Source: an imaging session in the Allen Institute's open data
# The mix of active inhibitory cells in visual cortex shifts when a mouse stops running

When this mouse ran, four in five inhibitory neurons in its primary visual cortex became more active. A minority, about one cell in eight and mostly within 150 µm of the surface, did the reverse. These cells sank as a run went on and recovered slowly once it was over, as though they kept a tally of roughly the last 20 seconds of movement.

How far a visual event reached into the network also depended on running. When an expected picture failed to appear, inhibitory cells at every depth became active if the mouse was still. If it was running, the response shrank to a mostly superficial set of cells. And the network signalled changes of picture most clearly during running, just when the mouse almost never reported them with a lick.

## The circuit and the experiment

Cortical inhibitory neurons come in several families. Parvalbumin (PV) cells inhibit the cell bodies of excitatory neurons, and somatostatin (SST) cells inhibit their dendrites. VIP cells mainly inhibit SST cells, which inhibit them in return. Neurogliaform cells and their relatives, common near the surface, release GABA more diffusely. Which family is active therefore determines where excitatory neurons are restrained.

In this six-month-old male mouse, inhibitory neurons of all families carried the calcium indicator jGCaMP8s. A two-photon microscope followed 525 of them, about 11 times a second, in eight planes of one 400 µm wide column. The four upper planes (36–146 µm deep) should cover layer 1 and upper layer 2/3. The four deep planes (192–302 µm) reach towards layer 4. Activity is given as percentage change in fluorescence (ΔF/F), and differences as points on that scale. The cells' molecular identities were not available, so every family name attached to them below is a guess.

For an hour, one of eight natural images flashed for 250 ms every 750 ms, and the mouse could earn water by licking when the image changed. On 186 occasions a flash was omitted. Five minutes of blank grey screen came before and after, and a short film ended the session. In this protocol the images belong to a second set, introduced after training and shown again here, so they were probably recent acquaintances rather than new.

The mouse seemed a reluctant worker, with a registered lick on only 32 of 339 changes. It ran almost continuously for the first 14 minutes, then alternated between running (32% of the time) and standing still (50%). Those alternations let the same cells be compared in both states under the same stimuli.

## Two small groups stand apart from the crowd

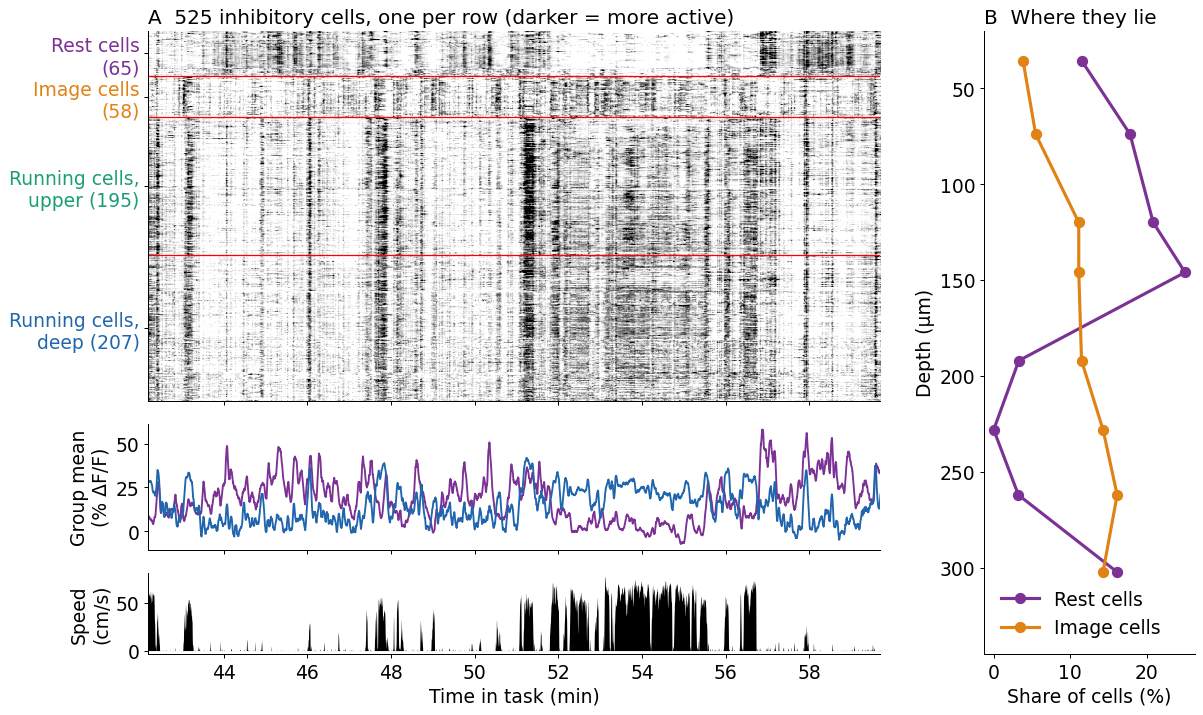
Sorted by how their activity rises and falls together, the cells form one large population and two small ones (panel A shows the last 17 minutes or so of the task). I name them for what they do. The 402 **running cells** are a continuum, divided here only by depth. The 58 **image cells** pulse with each flash. The 65 **rest cells** are most active when the mouse is still. Both small groups have soft edges, so their sizes depend on how the sorting is done, but their cores are stable. Sorted separately, the two halves of the task gave 61 and 73 rest cells, with 55 in common, and 51 and 55 image cells, with 44 in common.

Rest cells have a sharp laminar distribution (panel B). Fifty-two of them lie in the upper planes, and they make up a quarter of the cells at 146 µm. Between 192 and 262 µm they nearly vanish, to 4 of 200 cells. The few at 302 µm are doubtful members, only loosely coupled to the others. Sideways, rest cells are scattered among the other cells, with no clumping.

They also fluctuate together. Images and running together predict only 31% of a typical cell's flash-to-flash variance. In what remains, the average pair of cells correlates at 0.17 and pairs of rest cells at 0.36, although upper running cells come close, at about 0.3. Distance matters little: rest cells correlate at 0.39 within 50 µm of each other sideways, and at 0.34 when 200–300 µm apart. Such even coupling suggests a shared input covering the whole column, or electrical junctions among cells of one type.

Rest cells are not simply the mirror image of the crowd. Once stimulus and running are accounted for, the two groups fluctuate together (correlation 0.37 between their averages). Locomotion pulls apart cells that otherwise share much of their drive, which argues against a simple seesaw of mutual inhibition.

## Running is a switch for most cells and a slow dimmer for rest cells

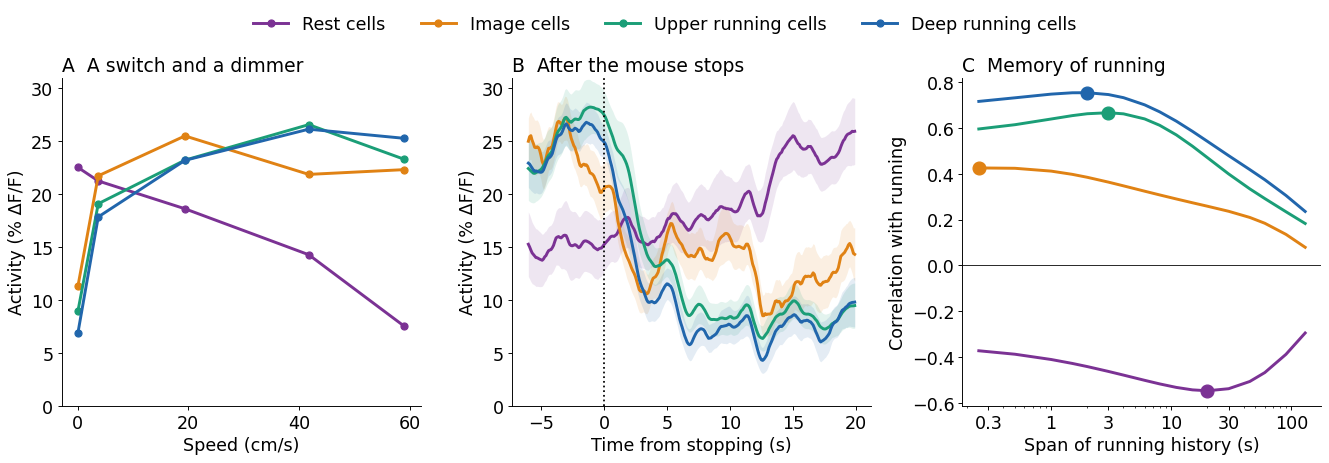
Running raised activity in 418 cells (80%) and lowered it in 48 (9%), of which 41 were rest cells. Running cells rose from 7% to 25% ΔF/F, while rest cells fell from 23% to 12%. Rest cells thus supplied about 29% of the population's summed signal in stillness and 7% during running.

The two effects follow different rules (panel A). Running cells gain more than half of their increase at speeds below 10 cm/s and then level off. Rest cells decline steadily, to a third of their resting level above 50 cm/s. When the mouse stops, running cells fall back within about five seconds. Rest cells barely move at first and climb over the next 15 to 20 seconds (panel B).

Each group has its own memory for movement (panel C). Image cells follow the running of the present moment, and running cells that of the last 2–3 seconds, much of which may be the decay of their calcium. Rest cells are best predicted by a fading average of running with a time constant of about 20 seconds (correlation −0.55, against −0.37 for present running). The same value emerged in both halves of the alternating period, though anything from 10 to 30 seconds fits nearly as well. Fast runs tended to be long runs, so part of the apparent speed dependence is this history. The slow recovery is a tendency rather than a fixed routine: it appeared after 13 of 18 clean stops, which alone is marginal evidence.

The preference for rest survives several challenges. Of 61 rest cells identified in the first half of the task, 54 were less active during running in the second. On the blank screen, 57 of the 65 still preferred rest, so the effect needs no pictures. In 43 of the 65, nearly all in the upper planes, even the uncorrected fluorescence fell during running, while the surrounding mesh of axons and dendrites, the neuropil, grew brighter.

Other work suggests a mechanism. Cholinergic axons in visual cortex carry a largely binary locomotion signal (Yogesh and Keller, 2024), which would suit the switch. Inhibitory subtypes that prefer rest tend to express more inhibitory acetylcholine receptors. PV basket cells are the clearest case, but one SST type, one VIP type and some neurogliaform cells also prefer rest (Bugeon and colleagues, 2022). From their shallow position, my guess is that the rest cells belong to one of the last two, and that slow receptor signalling or slowly fading arousal supplies the 20-second memory.

## A missing image reaches deeper when the mouse is still

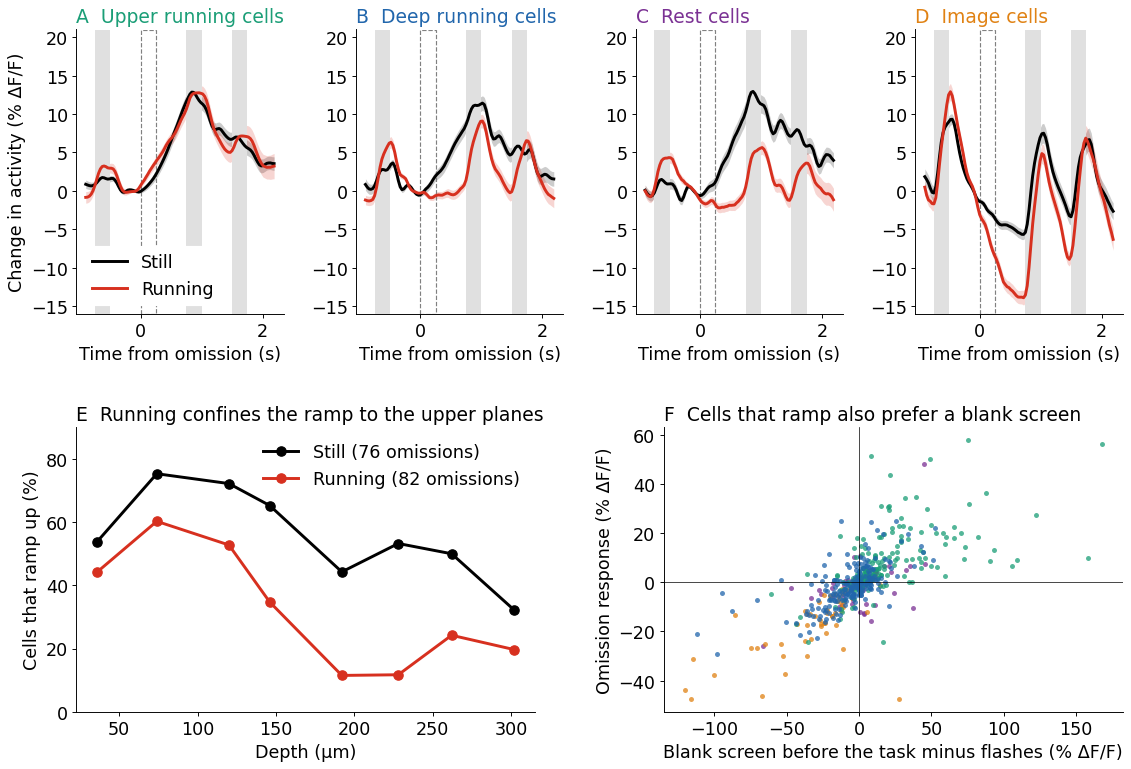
When a flash was omitted (dashed outline; grey bars are real flashes), 252 cells, or 48%, ramped upward until about 0.1 s after the next image arrived. VIP cells are known to ramp like this when familiar images are omitted (Garrett and colleagues, 2020). The surprise here is how many cells can do it, and how strongly that depends on state.

Panels A–D compare the two states within the alternating period. Upper running cells ramped regardless (panel A). Just before the next flash, relative to trials with an image, they had gained 9.5 points in stillness and 7.9 during running. Deep running cells gained 7.2 points in stillness and nothing during running (−0.7; panel B). Rest cells likewise went from 7.8 to −1.2 (panel C). Image cells, deprived of their input, fell in both states (panel D).

In all, 299 cells ramped in stillness and 172 during running, on similar numbers of omissions. The share fell from 68% to 48% in the upper planes, and from 46% to 16% in the deep planes (panel E). Time in the session does not explain this. Within the alternating period, with 33 omissions in each state, the counts were about 207 and 104. The pattern also held in the brightest cells with the neuropil fully subtracted. Omissions slowed the running mouse by about 7 cm/s, but deep cells and rest cells failed to ramp even when it kept its pace.

Deep cells and rest cells may lose the response for different reasons. Deep cells may have little room left to rise. Allowing for their higher starting level during running, along with image and time, halves the state difference and leaves it uncertain. The blank screen after the task points the same way. There, running cells sat at 26% ΔF/F in stillness and 28% during running, against 10% and 24% in the preceding ten minutes of flashes. Removing the pictures and starting to run may be two routes to the same high level, though this comparison rests on only 90 seconds of stillness, mostly during a surge of activity just after the flashes ended.

Rest cells have no such ceiling, because running lowers them, and their state difference survives the same allowance. Running appears to shut them off from the event. In stillness, meanwhile, an omission cannot simply be a small dose of the running state, since it drives rest cells up where running drives them down.

## The cells that ramp are cells that images hold down

A response to an absent image invites the reading that cortex is signalling a failed prediction. Most of the evidence here favours something plainer.

The ramp begins about 0.27 s before the image is due, in ordinary cycles as well as before omissions. A real flash cuts it short, and an omission lets it continue. More tellingly, a cell's omission response is predicted by how much it prefers a blank screen to the stream of flashes (panel F above; rank correlation 0.76, with the mouse running in both cases). That blank screen came before the task, when no rhythm had yet been set up to violate.

Of the 172 cells that ramped during running, 156 were more active on that blank screen than in the first two minutes of flashes, compared with a third of the other cells. The group dropped from 31% to 8% ΔF/F when the images began. After the task it stayed high for all five blank minutes, at 47% during running against 29% under the last ten minutes of flashes. It also overshot at first: with the mouse still, it averaged 51% for half a minute and then sank to 36%, so a passing surprise may ride on the lasting rise. The ramp of the upper running cells hardly grew over the hour, from 6.9 points to 7.5, though the mouse already knew the rhythm from training.

About a third of these inhibitory cells are thus suppressed by the flashing images, and an omission probably shows the first second of their release. This fits the known preference of VIP cells for weak stimuli and their suppression by strong ones (Millman and colleagues, 2020). It does not exclude an added contribution from expectation, which would take irregularly timed flashes to test.

## Image cells carry the picture and adapt slowly

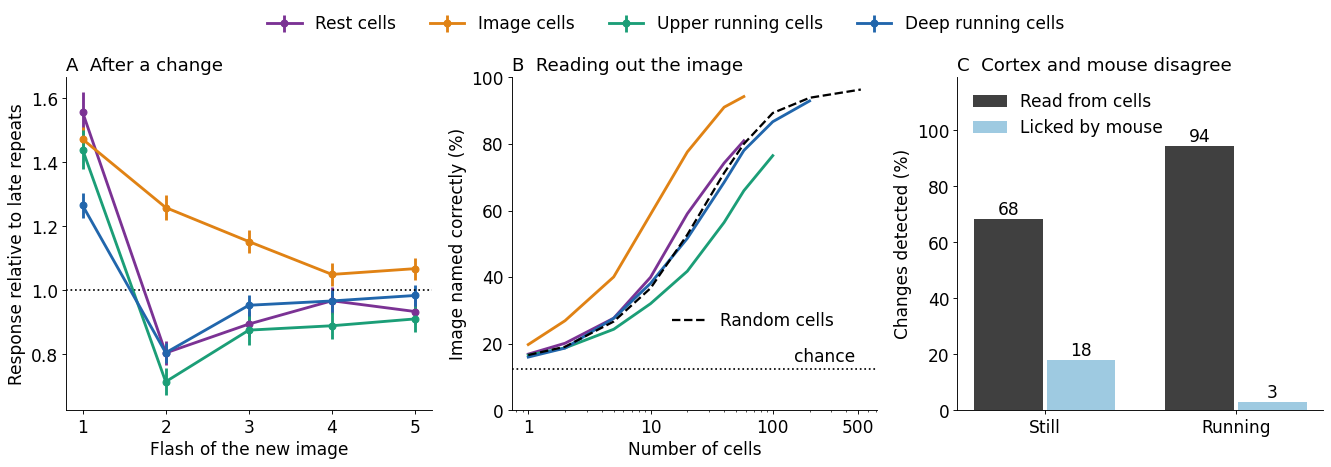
The image cells are the obvious candidates for doing the suppressing. They sat at their baseline on the blank screen after the task, at about 1% ΔF/F whether or not the mouse ran. During the flashes, running more than doubled their activity, from 10% to 23%. SST cells also need visual input before running affects them, but the match is imperfect: they lose the effect in darkness and keep it on a grey screen (Pakan and colleagues, 2016).

Image cells also adapt differently (panel A). Every group answered the first flash of a new image with 1.3 to 1.6 times its usual response, judged from spiking inferred from the calcium signal. On the second flash, image cells were still at 1.26 times their usual level, and they took until about the fourth to settle. All other groups dropped below normal on the second flash, to 0.71–0.81, and then largely recovered. Lingering inhibition from image cells would produce that undershoot, although synaptic depression could too.

Image cells know the most about the picture (panel B). On held-out flashes, 20 of them identified which of the eight images was showing 78% of the time, against 53% for 20 random cells and 12.5% by chance. All 58 reached 94%, a level that took about 200 random cells; the whole population reached 96%. Weak image preferences were nonetheless widespread, in 89% of cells, and a readout learned in one behavioural state remained 92–95% correct in the other. The neuropil alone gave 93%, so some weak preferences may be borrowed from it. Behaviour, a simpler two-way choice, could be read from very few cells: five random cells told running from stillness 87% of the time.

Direct evidence that image cells inhibit the others is thin. In stillness, the images that drove them best left rest cells lowest (correlation −0.72, across only eight images), but this relation was weak during running. The unexplained fluctuations of the two groups were also opposed (−0.23). However, that opposition all but disappears in inferred spiking and turns positive without neuropil correction. That image cells are SST cells holding down their neighbours remains a hypothesis.

## The network detects changes that draw no lick

A change of image enlarged the response of 280 cells (53%) and reduced it in hardly any. From the first 350 ms of activity, the population flagged 79% of the 307 changes that drew no lick, while wrongly flagging 4% of repeated images. The rise in activity identified the new image 97% of the time, whether or not the mouse licked.

State moved cortex and licking in opposite directions (panel C). The population detected 68% of changes in stillness and 94% during running, with similar false alarms. The mouse licked for 27 of 151 changes in stillness (18%) and 4 of 141 during running (3%). The contrast held within the alternating period alone. Its rare licks were not random, since it licked on none of 49 completed sham changes. Nor was the running mouse oblivious. After changes that drew no lick it briefly slowed by about 7 cm/s, against 1 cm/s after repeats, most clearly early in the task.

The change signal was somewhat larger before licks than before misses in stillness. But the difference was not reliable in the first 200 ms, and later it overlaps a small jolt of the brain that accompanied licking, so it cannot be taken as a decision signal. Most misses were evidently not failures of visual cortex to register the change. The likelier limit lay downstream, in motivation or in the cost of breaking off a run, and some licks may simply have gone unrecorded.

## How far this goes

This is one column in one weakly engaged mouse. There was no pupil measurement, so running stands in for arousal as well as movement. The lick sensor usually registered just one contact per reward and may have missed some licks, although misses generally lacked the jolt seen with licking.

The focal planes drifted by 5–11 µm. That probably explains why different cells appeared to dominate the first and last blank screens, and I draw no biology from that difference. Shifts of focus do not explain the rest cells, which preferred rest whether drift brightened or dimmed them. About eight cells seem to appear in both the 120 and 146 µm planes, too few to create the groups. The planes were imaged in pairs, one upper and one deep, so optics may contribute to the step between them.

Within those limits, the session shows that inhibitory neurons were not just quieter when this mouse stood than when it ran. A different mix of them was active, the shift took some 20 seconds to complete, and the same gap in the visual stream recruited nearly twice as many of them.

